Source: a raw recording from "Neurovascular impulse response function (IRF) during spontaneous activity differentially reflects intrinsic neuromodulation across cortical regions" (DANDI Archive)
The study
The authors use widefield imaging of dorsal cortex in awake, head-fixed mice to ask how spontaneous neuronal activity, neuromodulator release and haemodynamics relate, while tracking pupil, whisking and body movement.

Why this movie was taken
It is one of many resting-state recordings, with no stimulus; nobody chose it for what it shows. Female Thy1-jRGECO1a mouse with GRAB-NE and an implanted cannula; window over one hemisphere, anterior up (the picture may be rotated or mirrored). Left: population neuronal calcium (jRGECO1a). Middle: norepinephrine (GRAB-NE). Right: total haemoglobin (blood volume). All show the same field as change from each pixel's clip median; brighter is more. Single cells are not resolved. Black to white: calcium -6.3 to +12.1% dF/F, GRAB -4.1 to +5.4% dF/F, haemoglobin -3.0 to +3.2 uM. The clip covers 54 s in 181 frames, 0.3 s apart; every second middle and right frame is interpolated. Fluorescence was corrected for haemoglobin absorption, but vessel artefacts can remain; motion and bleaching were not corrected here. No spatial scale. Behaviour: pupil about 28% of eye diameter until 10 s, widest (57%) at 22-24 s, then 34-39% by 46-54 s; whisking and movement increase from about 8 s.

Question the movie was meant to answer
How do calcium, norepinephrine and blood volume vary across cortex and in time during spontaneous changes in arousal, and how do they relate?

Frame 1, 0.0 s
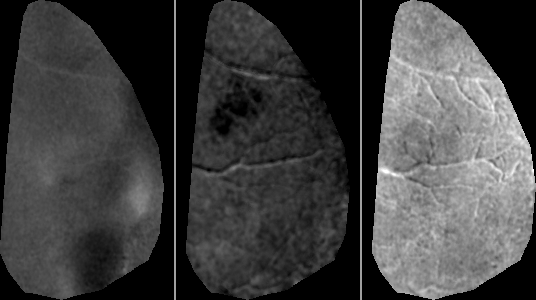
The dorsal cortex of this awake mouse combines three coupled systems. Thy1-expressing neurons, mostly excitatory, report pooled spiking and synaptic drive through jRGECO1a. Locus coeruleus axons spread diffusely through cortex and release norepinephrine, which GRAB-NE senses outside the cell. Pial arteries and veins, with the capillary bed below, set total haemoglobin. In other work, local activity dilates arterioles within a second or two. Norepinephrine is often thought to constrict vessels and so favour active regions, though reports of its effect on blood flow conflict (PMC12516802). Arousal engages both, so blood volume need not simply follow calcium. The recording tests how these influences balance as arousal rises spontaneously.

The mouse begins in low arousal, with a small pupil and little movement. Norepinephrine is below its clip median nearly everywhere, lowest in an anterior-medial patch, while blood volume is modestly above its median across most of the window. That pairing fits weak noradrenergic constrictor tone, but one frame cannot establish cause. Neuronal calcium is near its median and not uniform: a lateral focus is more active and a posterior territory, probably visual cortex, is quieter, suggesting regional rather than global activity. The paired light and dark edges along large vessels probably reflect slight brain displacement, so I would not read them as vessel diameter changes or local norepinephrine release.

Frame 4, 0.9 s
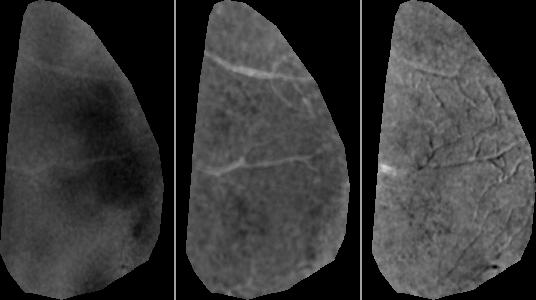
Cortical neurons are passing activity rapidly between regions while the mouse remains in low arousal. The lateral calcium focus shifts slightly backward by 0.3 s, then disappears by 0.6 s as frontal and anterolateral cortex become more active. By 0.9 s that activity has faded, leaving a broad lateral territory below its median. The posterior quiet patch had also largely recovered by 0.3 s. Such brief regional shifts probably reflect alternating synchronous drive and silence through corticocortical and thalamic circuits; they could be travelling or sequential activity, which this sampling cannot separate.

Apparent norepinephrine moves toward its median across the window, and the low anterior-medial patch weakens as blood volume falls widely. A small noradrenergic pulse is possible, but vessels brighten strongly in the GRAB signal, so residual haemoglobin absorption or pulsation could create part of this opposition. The change is too quick and sparsely measured to show norepinephrine constricting vessels, so the opening pairing should not be taken as sustained low tone.

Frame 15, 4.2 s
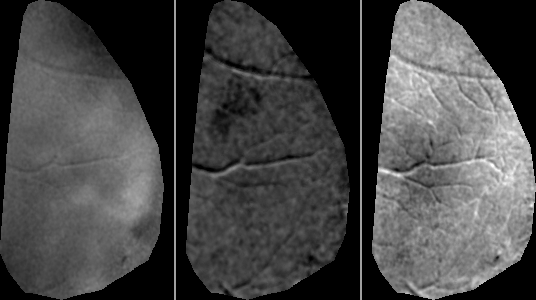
Cortical neurons swing between regional silence and drive while arousal remains low. A brief lateral calcium focus at 1.5 s gives way to anterolateral drive at 1.8 s and a lateral lull at 2.1 s. Anterolateral cortex then drops to the bottom of the calcium scale at 2.4 s as a lateral territory, possibly whisker somatosensory cortex, becomes active. The trough lifts by 3.0 s, returns at 3.3 s and is gone by 3.6 s. Activity then broadens forward and medially, leaving much of cortex above its median by 4.2 s, with frontal and posterolateral pockets still low. This probably reflects synchronous network pauses and rebound; in other mice, anterior lateral cortex also varies most at rest (PMC10592480).

Blood volume reaches a trough at 1.8 s and refills across the window by 2.4 s, then levels off. GRAB-NE falls between 1.2 and 1.8 s, just before this, so easing constriction is possible. But GRAB-NE rises slightly during the refilling itself, and its further decline from 2.4 to 4.2 s, when the anterior-medial low patch returns, brings no more blood. Blood volume rises even over the silent anterolateral cortex, so activity at that instant cannot explain it. Delayed dilation from earlier drive could, as could vasomotion or pressure changes, given so fast and wide a rise. The vessel edges reverse polarity, favouring brain displacement over diameter change.

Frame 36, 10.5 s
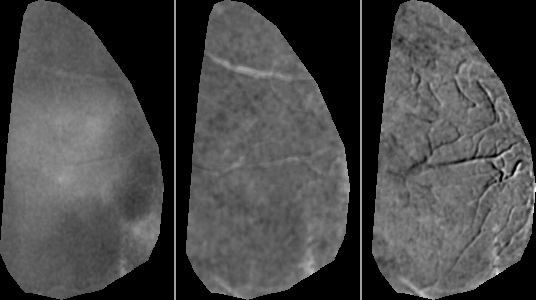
The cortex is leaving low arousal, and norepinephrine rises for good only after movement has begun. Before that, neurons still alternate between regional silence and drive. Posterior cortex falls silent at 5.4 s while a lateral focus becomes active; by 6.3 s lateral cortex is at the bottom of the calcium scale while medial and posterior territories are active, and most of cortex is low at 7.2 s, before a lateral focus fires at 7.5 s. These deep troughs then lift, last from lateral cortex, leaving a milder, broad medial-central activation by 10.5 s. This probably reflects arousal and movement-related input suppressing synchronous pauses.

GRAB-NE has two troughs, at 7.2 and 9.0 s, with a partial rise between them at 8.4 s; the anterior-medial low patch is present in both. GRAB-NE then climbs across the window between 9.0 and 9.6 s, as movement increases but before the pupil has visibly widened, consistent with diffuse locus coeruleus release. Blood volume also rises between 7.2 and 8.4 s, so haemoglobin absorption alone does not readily explain that first norepinephrine step. Blood volume begins to fall at 9.0 s, when GRAB-NE is back at its low, and keeps falling through the sustained rise. Delayed constriction from the brief 8.4 s rise could have started this, but the reduced neuronal drive around 7 s or movement-related pressure changes could too. New vessel edges at 10.5 s suggest movement displaced the brain.

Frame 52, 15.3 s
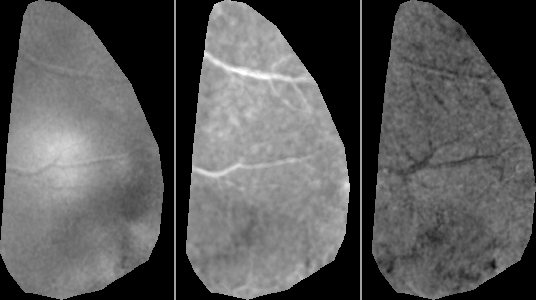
Movement-related cortical drive and rising norepinephrine now act together, with blood volume as their mixed readout. Medial-central neurons, perhaps in limb or trunk sensorimotor cortex, activate strongly at 11.4 s. That activity extends anterolaterally by 12.0 s, fades by 13.8 s, resumes at 14.4 s and is most compact and intense at 15.3 s. The deep, widespread troughs of low arousal do not return, which favours recurrent movement-related input over synchronous pauses; body movement and whisking stay raised throughout, and in other mice limb sensory cortex is strongly active during locomotion (PMC10592480).

GRAB-NE steps up across most of the window by 12.0 s, holds a plateau to 14.4 s, then climbs to its highest level so far by 15.3 s, fitting diffuse locus coeruleus release. Blood volume stays higher over recently active central cortex at 12.0 s, consistent with local dilation, then falls widely to a low at 13.2 s. Since this follows the norepinephrine step by about a second, delayed noradrenergic constriction is plausible. Yet blood volume recovers by some 1.6 uM between 13.2 and 14.4 s while GRAB-NE hardly changes, so norepinephrine level alone cannot set it, and absorption cannot be driving GRAB-NE there; vasomotion or pressure changes may contribute. The deepest posterior fall coincides with a posterior-medial GRAB-NE low, which may be overcorrection for haemoglobin rather than less norepinephrine.

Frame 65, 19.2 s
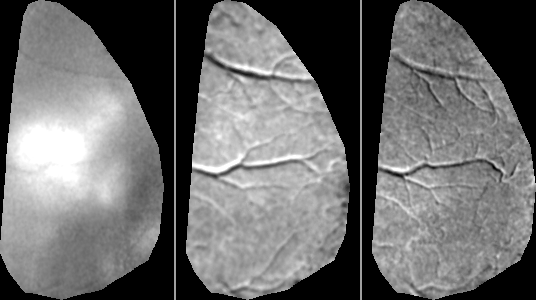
Cortical drive recurs in bursts while norepinephrine stays raised, and blood volume shows local dilation within wide swings. The medial-central calcium focus is gone by 15.9 s, when lateral cortex briefly activates. Drive is modest until 17.7 s, when central and posterior neurons, probably including visual cortex, activate together for about half a second. Medial-central neurons then fire far more strongly at 19.2 s, recruiting anterolateral and, more weakly, posterior cortex. The return to the same site supports recurrent sensorimotor engagement.

Blood volume rises at 16.2 s, most over central cortex and about a second after that focus peaked, as neurovascular coupling predicts. It then falls broadly to 18.0 s. Most of this fall comes while GRAB-NE is flat or declining, before GRAB-NE jumps at 18.0 s together with the broad calcium burst, so that jump cannot have started it; delayed constriction from the GRAB-NE peak near 15.6 s remains possible. Blood volume rebounds by 18.6 s with GRAB-NE still high, about a second after the 17.7 s burst, so delayed dilation is a good candidate, though the rise is wide enough for pressure or movement to contribute. Strong vessel edges by 19.2 s suggest body movement displaced the brain. The deepest posterior-medial fall again coincides with low GRAB-NE, so imperfect haemoglobin correction may matter there.

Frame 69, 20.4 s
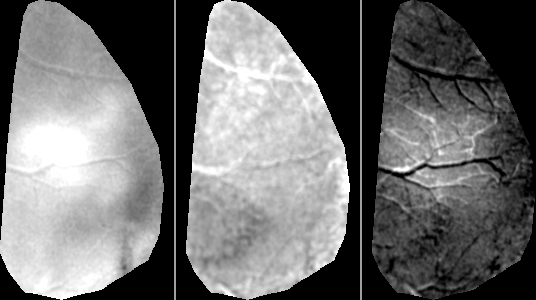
Blood volume now divides into a central zone supplied by active cortex and a surrounding zone that is losing blood. Medial-central neurons keep firing strongly, with a brief dip at 19.8 s, and activity spreads to posterior-medial and posterior cortex by 20.1 s, while a lateral territory stays quieter. About a second after the 19.2 s burst, fine vessels over the active centre brighten along their length. This one-signed gain fits arteriolar dilation better than displacement, as neurovascular coupling predicts.

Frontal, lateral and posterior blood volume falls progressively from 19.8 s as GRAB-NE rises frontally and laterally, so noradrenergic constriction is probably being overridden locally by neuronal drive. Posterior blood volume starts falling before calcium rises there, so that activity may simply not yet have its vascular response. The posterior-medial patch again pairs low GRAB-NE with low haemoglobin, perhaps through haemoglobin overcorrection. Large vessels darken while brightening in GRAB-NE, so that vessel signal probably includes residual absorption.

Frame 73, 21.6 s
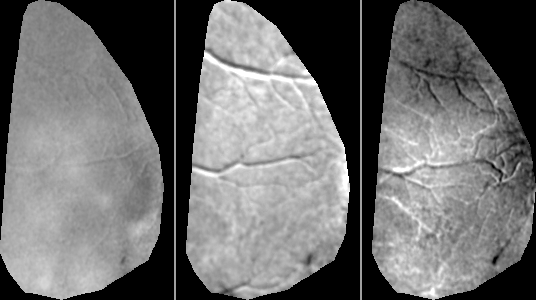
Blood supply is now catching up with posterior neuronal activity as that activity subsides. Medial-central firing weakens from 20.7 s, while posterior cortex, probably visual areas, reaches its strongest activity. Posterior calcium then falls in turn. By 21.6 s the strong pattern has faded into a broad activation that is still well above the clip median, weakest in the lateral territory and frontally.

Central vessels continue to brighten until 21.0 s, then weaken. Posterior blood volume climbs from its trough at 20.4 s to above its median by 21.6 s, roughly a second after posterior calcium peaked. This supports the delayed vascular response suggested earlier: dilation follows neuronal drive from central to posterior cortex. Frontal cortex, among the least strongly recruited, stays low in blood, fitting noradrenergic constriction with weaker opposing drive.

GRAB-NE remains raised but becomes more uniform. Its posterior-medial low patch fades as haemoglobin recovers, strengthening the suspicion of overcorrection there, although norepinephrine spread is possible. Paired vessel edges at 21.6 s indicate renewed displacement.

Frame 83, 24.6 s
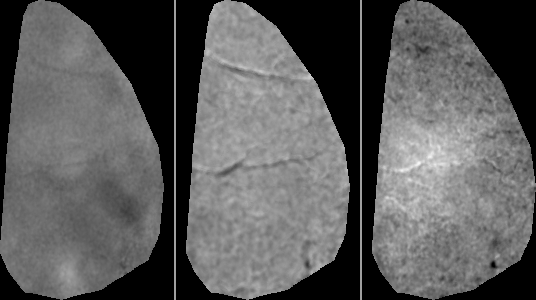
Norepinephrine reaches its highest level so far at 22.2 s, at about the time the pupil is widest, and blood volume keeps falling for nearly two seconds as it declines. At 22.2 s medial-central neurons fire another intense burst with GRAB-NE high, especially frontally and centrally. The burst collapses by 22.5-22.8 s and returns only weakly at 24.0 s. By 24.6 s calcium is only slightly above its median, lowest posterolaterally, with a small posterior focus.

GRAB-NE falls steadily to 24.6 s but is then still more than 1% above its median, suggesting less release and continued clearance. Blood volume falls widely until 24.0 s. The centre is spared: it gains blood at 22.8 s, about half a second after the burst, so neuronal drive probably offsets constriction locally. Blood volume then rebounds across cortex within 0.6 s and ends highest over the centre. A continued fall while norepinephrine declines fits constriction lagging release, and the rebound fits waning tone plus delayed central dilation from the 24.0 s drive. So abrupt a change may also include movement; vessel edges nearly vanish with it, suggesting the brain settled back. A posterior patch again loses GRAB-NE and haemoglobin together, then recovers, supporting overcorrection.

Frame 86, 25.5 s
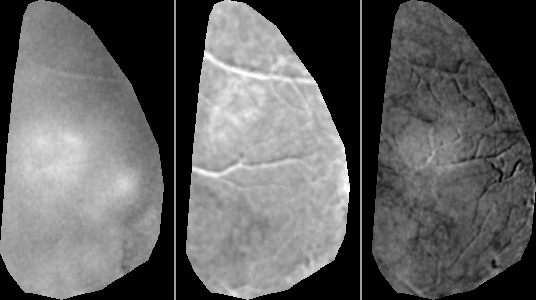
Cortical neurons start a new burst while blood drains from most of the window, so blood supply here is not following concurrent activity. A small posterolateral focus becomes active at 24.9 s. Frontal and lateral cortex follow at 25.2 s with the centre still quiet; by 25.5 s frontal drive has faded and medial-central, lateral and posterior cortex are active. This order would fit motor or whisker-related drive recruiting sensorimotor cortex, but it is only one burst.

Blood volume is already falling at 24.9 s, as GRAB-NE begins to climb, and is low nearly everywhere by 25.5 s. Fine central vessels stay brighter, probably residual dilation from earlier firing, since this burst is too recent, while lateral vessels darken, consistent with constriction. GRAB-NE returns to about 2.4% above its median, so the 24.6 s low was a dip within a sustained elevation. Large vessels brighten in GRAB-NE, which marks residual absorption, and absorption or movement may inflate this reversal.

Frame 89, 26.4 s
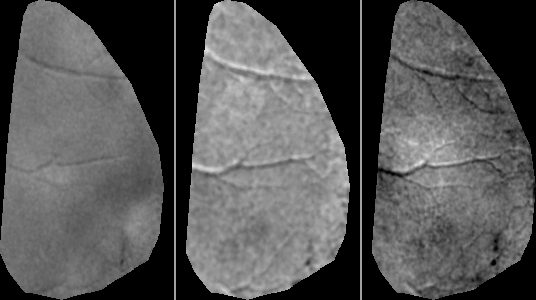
The central cortex now receives its delayed blood supply, after the burst that probably called for it has ended. Medial-central neurons keep firing at 25.8 s, with the strongest drive shifting to the back of that territory, while lateral and posterior activity collapses. The centre then fades by 26.1 s, and at 26.4 s calcium is near its median apart from a quiet lateral band and a small posterolateral focus.

Blood volume bottoms near 25.8 s, then recovers by 26.4 s, most strongly over the centre, where fine vessels brighten. This roughly one-second lag again fits neurovascular coupling. Posterior cortex recovers less, in keeping with its weaker, briefer drive.

GRAB-NE is highest frontally and centrally at 25.8 s, then declines as blood returns, so easing noradrenergic constriction may contribute to the wider recovery. Residual absorption could also produce this opposition, and new vessel edges suggest displacement. The posterior patch remains low in both signals, still consistent with overcorrection.

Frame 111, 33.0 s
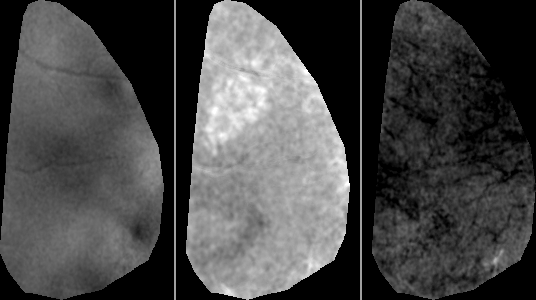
Norepinephrine surges again some ten seconds after the pupil was widest, and blood drains across the whole cortex as neuronal drive wanes. Broad lateral firing at 27.0 s shrinks to a small focus by 27.6 s and gives way to lateral quiet at 28.5 s. Medial-central and lateral neurons fire again, moderately, at 29.1-29.7 s, during one of the strongest bouts of body movement. Posterior cortex follows at 30.9 s, a centre-to-posterior order seen before but weak here, and more than a second apart.

GRAB-NE rises and falls repeatedly, nearly returning to its median at 31.2 s, and blood volume swings too, filling briefly across the window at 28.8 s and again at 31.2-31.8 s. From 31.2 s GRAB-NE climbs for almost two seconds. Blood volume starts falling after 31.8 s and by 33.0 s is the lowest yet, while calcium is low over the centre and in a posterolateral pocket. Here the norepinephrine rise leads the blood fall slightly, and noradrenergic constriction with little opposing drive fits well; movement-related pressure changes cannot be excluded. Vessel edges are nearly absent, so displacement explains little.

GRAB-NE looks highest in the anterior-medial patch that was lowest at rest. That patch tends to brighten relative to its surroundings when local blood volume falls and to darken when it rises, so residual haemoglobin absorption probably exaggerates its swings, with denser innervation or sensor expression possibly adding.

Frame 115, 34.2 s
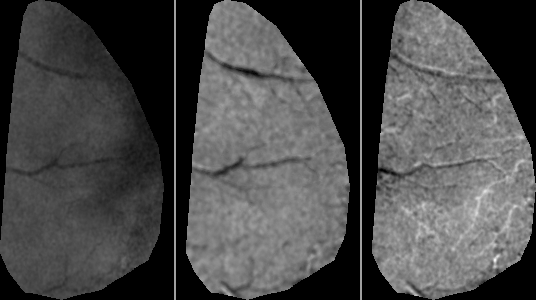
Blood is refilling the cortex even though its neurons are growing quieter, so concurrent drive cannot explain the recovery. Blood volume recovers modestly by 33.6 s, most along the lateral edge, then strongly across the window by 34.2 s, when posterior and lateral cortex are fullest. Branching lateral vessels that were dark at 33.0 s become bright along their length. This one-signed reversal suggests arterial branches, probably of the middle cerebral artery, constricted and then dilated.

Calcium shows only brief lateral foci at 33.6 and 33.9 s, then falls below its median nearly everywhere, lowest laterally and frontally. Easing noradrenergic tone is therefore a leading candidate: GRAB-NE falls steeply and its anterior-medial bright patch disappears by 34.2 s. Yet the main GRAB-NE drop and the main refilling happen in the same 0.6 s step, and the first recovery starts while GRAB-NE is still high, whereas relaxation should lag falling norepinephrine. Delayed dilation from earlier posterior and lateral firing, or pressure changes, may contribute.

The steep GRAB-NE drop, and the fading patch in particular, may include residual absorption; the posterior-medial territory drops much less, as expected where haemoglobin is overcorrected. Large-vessel edges return from 33.3 s, suggesting movement.

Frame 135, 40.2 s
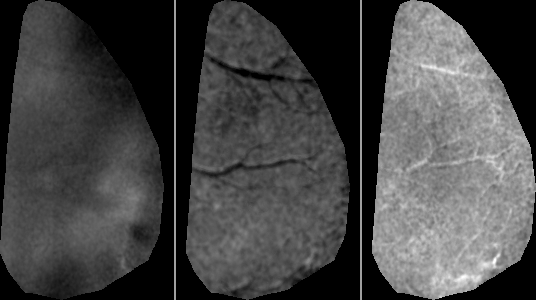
The cortex is drifting back toward its low-arousal mode: norepinephrine falls in steps, blood volume climbs, and neurons again alternate between regional drive and silence. A posterolateral calcium focus at 35.1 s fades by 36.3 s, and an anterolateral edge activates at 37.2 s, then goes quiet as lateral cortex fires at 38.1 s. Most of cortex is low at 39.3 s, deepest laterally, before lateral drive returns at 40.2 s. No strong medial-central bursts appear, and body movement falls close to its resting level from 36 s, suggesting that movement-related input has waned, although the pupil is still wider than at the start.

Blood volume now rises more in the surrounding cortex than at the centre, reversing the earlier pattern, as expected without central drive. Lateral branches brighten by 39.3 s, about a second after lateral firing, fitting delayed dilation; frontal gains without comparable drive point to weaker constrictor tone or a general rise.

GRAB-NE still shows brief rises, at 36.0 and 37.8 s, suggesting small pulses of release on a declining level, and the blood dip near 38.1 s accompanies the second, although vessel edges then make it uncertain. After a last rise to 39.6 s GRAB-NE drops widely by 40.2 s, when its anterior-medial low patch returns faintly. Haemoglobin falls slightly in that step, so absorption would have raised GRAB-NE and cannot explain the drop.

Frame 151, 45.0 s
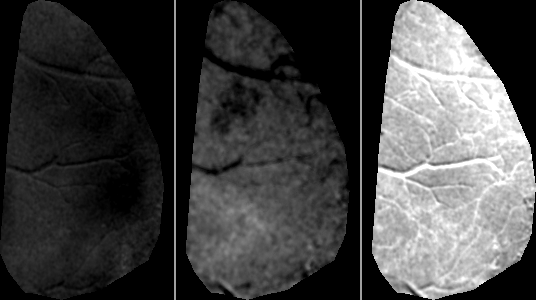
The cortex moves deeper into a quiet, blood-filled state, though its norepinephrine and blood volume waver on the way. Lateral-edge neurons are active at 41.1-41.7 s, fall silent at 42.0 s and fire again at 42.6 s, and a central to anterolateral focus joins at 43.5 s. This drive fades, and by 45.0 s calcium is low across the cortex, deepest laterally.

Blood volume falls by 41.4 s, rises at 42.6 s, falls again by 43.8 s, then surges almost everywhere by 45.0 s. Fine branches brighten along their length, which favours widespread dilation, although paired edges on large vessels show displacement too. GRAB-NE barely changes through the first of these swings: it is rising slightly when blood peaks at 42.6 s and falling when blood dips at 43.8 s, so norepinephrine does not readily explain them, and vasomotion or pressure changes may. Only the final surge comes with a clear GRAB-NE fall, and the anterior-medial low patch deepens with it. Easing noradrenergic constriction fits that step, with delayed dilation from the 43.5 s firing possibly adding, but residual absorption could exaggerate both the GRAB-NE patch and the calcium fall. The lateral trough has no matching blood maximum, so some silence there is probably neuronal.

Posterior-medial GRAB-NE does not share the fall and edges up as haemoglobin rises, again suggesting overcorrection.

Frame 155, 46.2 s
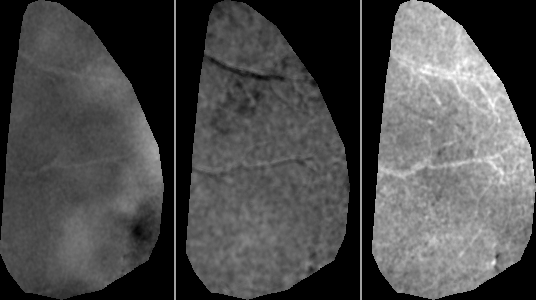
Cortical neurons come out of the shared lull and resume firing in brief regional turns, while the cortex loses much of its extra blood. By 45.6 s frontal and lateral neurons have recovered most, the lateral group close to the territory that was just silent. At 45.9 s both fall quiet as drive shifts to posterolateral and posterior cortex. By 46.2 s the lateral edge fires again beside a small, deeply silent posterolateral focus. Blood volume is already falling after 45.6 s, so residual absorption would not predict that calcium drop; it is probably neuronal, as in the synchronous pauses of low arousal.

Blood volume holds its peak until 45.6 s, then falls widely by 46.2 s, ending lowest at the centre and posteriorly and highest frontally. GRAB-NE rises in the same step and its anterior-medial low patch weakens, so renewed mild constriction is possible, but the preceding lull could also withdraw dilation after a delay. Lateral branches fade despite new firing, whose vascular response may still be pending. Posterior-medial GRAB-NE rises much less than elsewhere as haemoglobin falls, still consistent with overcorrection. Paired vessel edges vanish by 45.6 s, so displacement probably exaggerated the 45.0 s vessel contrast.

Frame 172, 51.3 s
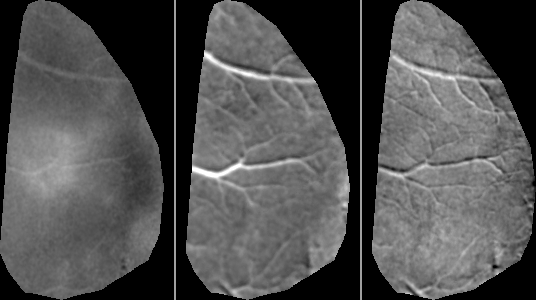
The cortex cycles through another quiet, blood-filled state, then a medial-central burst returns with the strongest body movement of the clip so far. Until then, neurons keep the low-arousal pattern: lateral cortex fires strongly at 48.0 s while the anterolateral edge is silent. The active lateral zone narrows by 48.6 s, and lateral cortex is deeply quiet at 49.5-49.8 s.

Blood volume stays modest to 49.2 s, then surges almost everywhere by 50.4 s, with branches bright along their length. Calcium is low except posterolaterally, so local drive cannot explain so wide a rise. GRAB-NE falls at 49.8 s, when blood has only begun to rise, so easing constriction may start the surge; but GRAB-NE climbs again over most of cortex during its steepest part, so it cannot account for it alone. The anterior-medial GRAB-NE patch stays dark and posterior GRAB-NE rises, the pattern expected from under- and overcorrection for the added haemoglobin.

Blood volume then drops sharply by 51.0 s, before the main GRAB-NE climb. By 51.3 s medial-central neurons activate, GRAB-NE rises and blood volume is near its median. Renewed norepinephrine release is plausible, but the early fall points to other influences as well, such as movement-related pressure, and strong vessel edges with bright large vessels in GRAB-NE imply displacement and residual absorption. Movement-related drive is therefore intermittent in this calmer phase.

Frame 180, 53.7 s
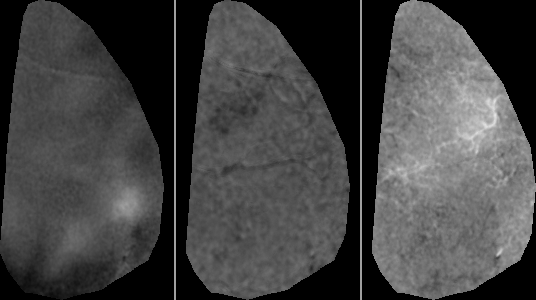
The cortex directs blood to the territory that has just fired, one of the clip's clearest cases of local neurovascular coupling. The medial-central burst spreads anterolaterally by 51.6 s. An anterolateral focus, perhaps whisker or forelimb cortex, then fires intensely at 52.2 s and fades by 52.8 s. Fine arterial branches over that focus brighten between 52.2 and 52.8 s and are brightest at 53.4 s, after firing has ended and about a second behind its peak. The gain reaches medially by 52.8 s, linking both recently active zones, and outlasts the vessel edges, so dilation explains it better than displacement.

Elsewhere blood volume falls until about 52.2 s. GRAB-NE drops widely by 52.8 s, with its anterior-medial low patch returning, while frontal blood is still low; frontal cortex partly refills by 53.4 s. That order fits easing noradrenergic constriction, although large vessels reversing in GRAB-NE show residual absorption or movement.

By 53.7 s calcium is mostly low except for a new posterolateral focus and weaker posterior activity, probably a return to regional low-arousal firing. Any vascular response to that focus would still be pending.

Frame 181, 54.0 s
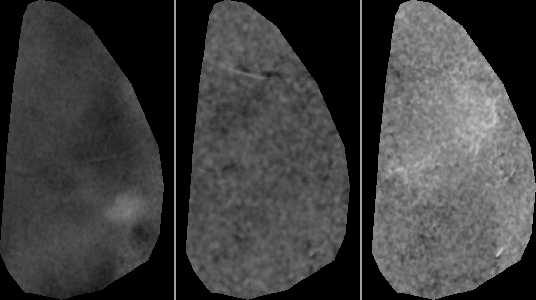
The cortex ends the clip with dilation easing over the territory that fired about two seconds ago, while a new site fires without a visible blood response yet. The posterolateral neurons weaken slightly and their focus extends medially, and a small territory just behind and lateral to them falls deeper into silence. Posterior drive disappears and anterolateral cortex quietens, probably another brief low-arousal handover between regions.

The arterial branches over the anterolateral cortex lose much of their brightness, but a diffuse blood gain remains around them. Arterioles may be relaxing toward baseline while blood still fills the capillary bed, as in other work, though displacement, suggested by paired vessel edges in GRAB-NE, could blur the branches. Blood volume over the posterolateral focus is not raised, as expected if its response lags by about a second; the clip ends too soon to test this.

Norepinephrine barely changes, so local drive and vascular delay better explain this step than a new noradrenergic shift.

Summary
Excitatory neurons, diffuse noradrenergic axons and pial arterioles act together here: neuronal drive probably dilates vessels locally after about a second, while norepinephrine may constrict them more widely. From 0 to 9 s, in low arousal, cortical regions alternated between drive and silence with low norepinephrine. After movement began, norepinephrine climbed from 9.0 s, before the pupil had visibly widened, and the deep, widespread calcium troughs gave way to recurrent medial-central activity (11.4, 15.3, 19.2-20.4, 22.2, 25.5 s), probably sensorimotor, with a joint central and posterior burst at 17.7 s. Norepinephrine was highest at 22.2 s and stayed raised, with deep dips, until about 33 s. Blood volume swung widely every few seconds but was partly spared or restored over active territories, and was lowest at 33.0 s. Blood then refilled the cortex while calcium was low (34.2 s). As norepinephrine declined, the cortex drifted back to regional alternation, with high blood volume and quiet neurons at 45.0 and 50.4 s. Medial-central drive returned at 51.3 s with strong movement; anterolateral cortex fired at 52.2 s and its arterial branches had brightened by 52.8 s. That dilation was easing at 54.0 s.

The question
Partly answered. Calcium varies regionally and within fractions of a second: separate foci in low arousal (0.0, 54.0 s) and strong medial-central bursts in arousal (19.2, 25.5 s). Norepinephrine varies more uniformly, low at rest and raised from about 12 to 33 s. Averaged over cortex it rises and falls with calcium (correlation 0.8), so their effects are hard to separate. Blood volume relative to the rest of cortex follows local calcium by about 0.6-1.2 s, both here and in a second recording of this mouse (examples 19.2-21.0, 20.7-21.6, 52.2-53.4 s). Blood volume broadly opposes norepinephrine over the clip (correlation -0.6), most in frontal cortex and not at all over the medial centre, where drive is strongest.

That opposition is weaker evidence for constriction than it looks. Its rapid part is mostly simultaneous rather than delayed, and several blood swings have no matching norepinephrine change (13.2-14.4, 41-44 s) or the wrong direction (49.8-50.4 s). Across-cortex opposition was nearly absent in the second recording of this mouse. In a control mouse, a mutant sensor that should not respond to norepinephrine still brightened along large vessels, and across cortex by about 1% as the pupil dilated, so part of the GRAB-NE signal may not be norepinephrine. Blood was sampled only every 0.6 s, so respiration or pulsation could appear as slower swings. One main arousal episode and brain movement limit this further; these frames do not prove that norepinephrine constricts the vessels.

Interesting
1. Posterior cortex was recruited after the medial-central burst at 19.2-20.7 s, and blood followed in the same order. Movement signals may reach visual cortex after sensorimotor cortex; in other mice both activate at locomotion onset (PMC10592480). Confidence is low: posterior cortex joined without clear delay at 11.4, 17.7 and 25.5 s, a later sequence (29.7-30.9 s) was weak, and across the aroused period the two are best correlated at zero lag. Aligning many bursts to movement onset, then silencing medial-central cortex, would test it.

2. An anterior-medial patch has the largest GRAB-NE swings, lowest near 0.0, 7-9 and 45 s and highest at 22.2 and 33.0 s. It darkens relative to its surroundings when local blood volume rises, here and in a second recording of this mouse, where it darkened during an aroused burst. Residual haemoglobin absorption therefore probably explains much of it, with denser axons, uneven sensor expression or the cannula possibly adding. A posterior-medial territory does the reverse, moving with haemoglobin; a medial zone in the mutant-sensor mouse does so too, which supports overcorrection. Histology of axons and sensor, and the mutant sensor in the same territories, would separate these.

3. Blood volume surged across the cortex within about a second or two while calcium was mostly low (33.0-34.2, 43.8-45.0, 49.2-50.4 s). GRAB-NE fell during the first two but rose during the steepest part of the third, so fading noradrenergic tone cannot be the only cause. Vasomotion or pressure changes could contribute; confidence in any one is low. Recording respiration and blood pressure, and blocking adrenergic receptors locally, would test this.

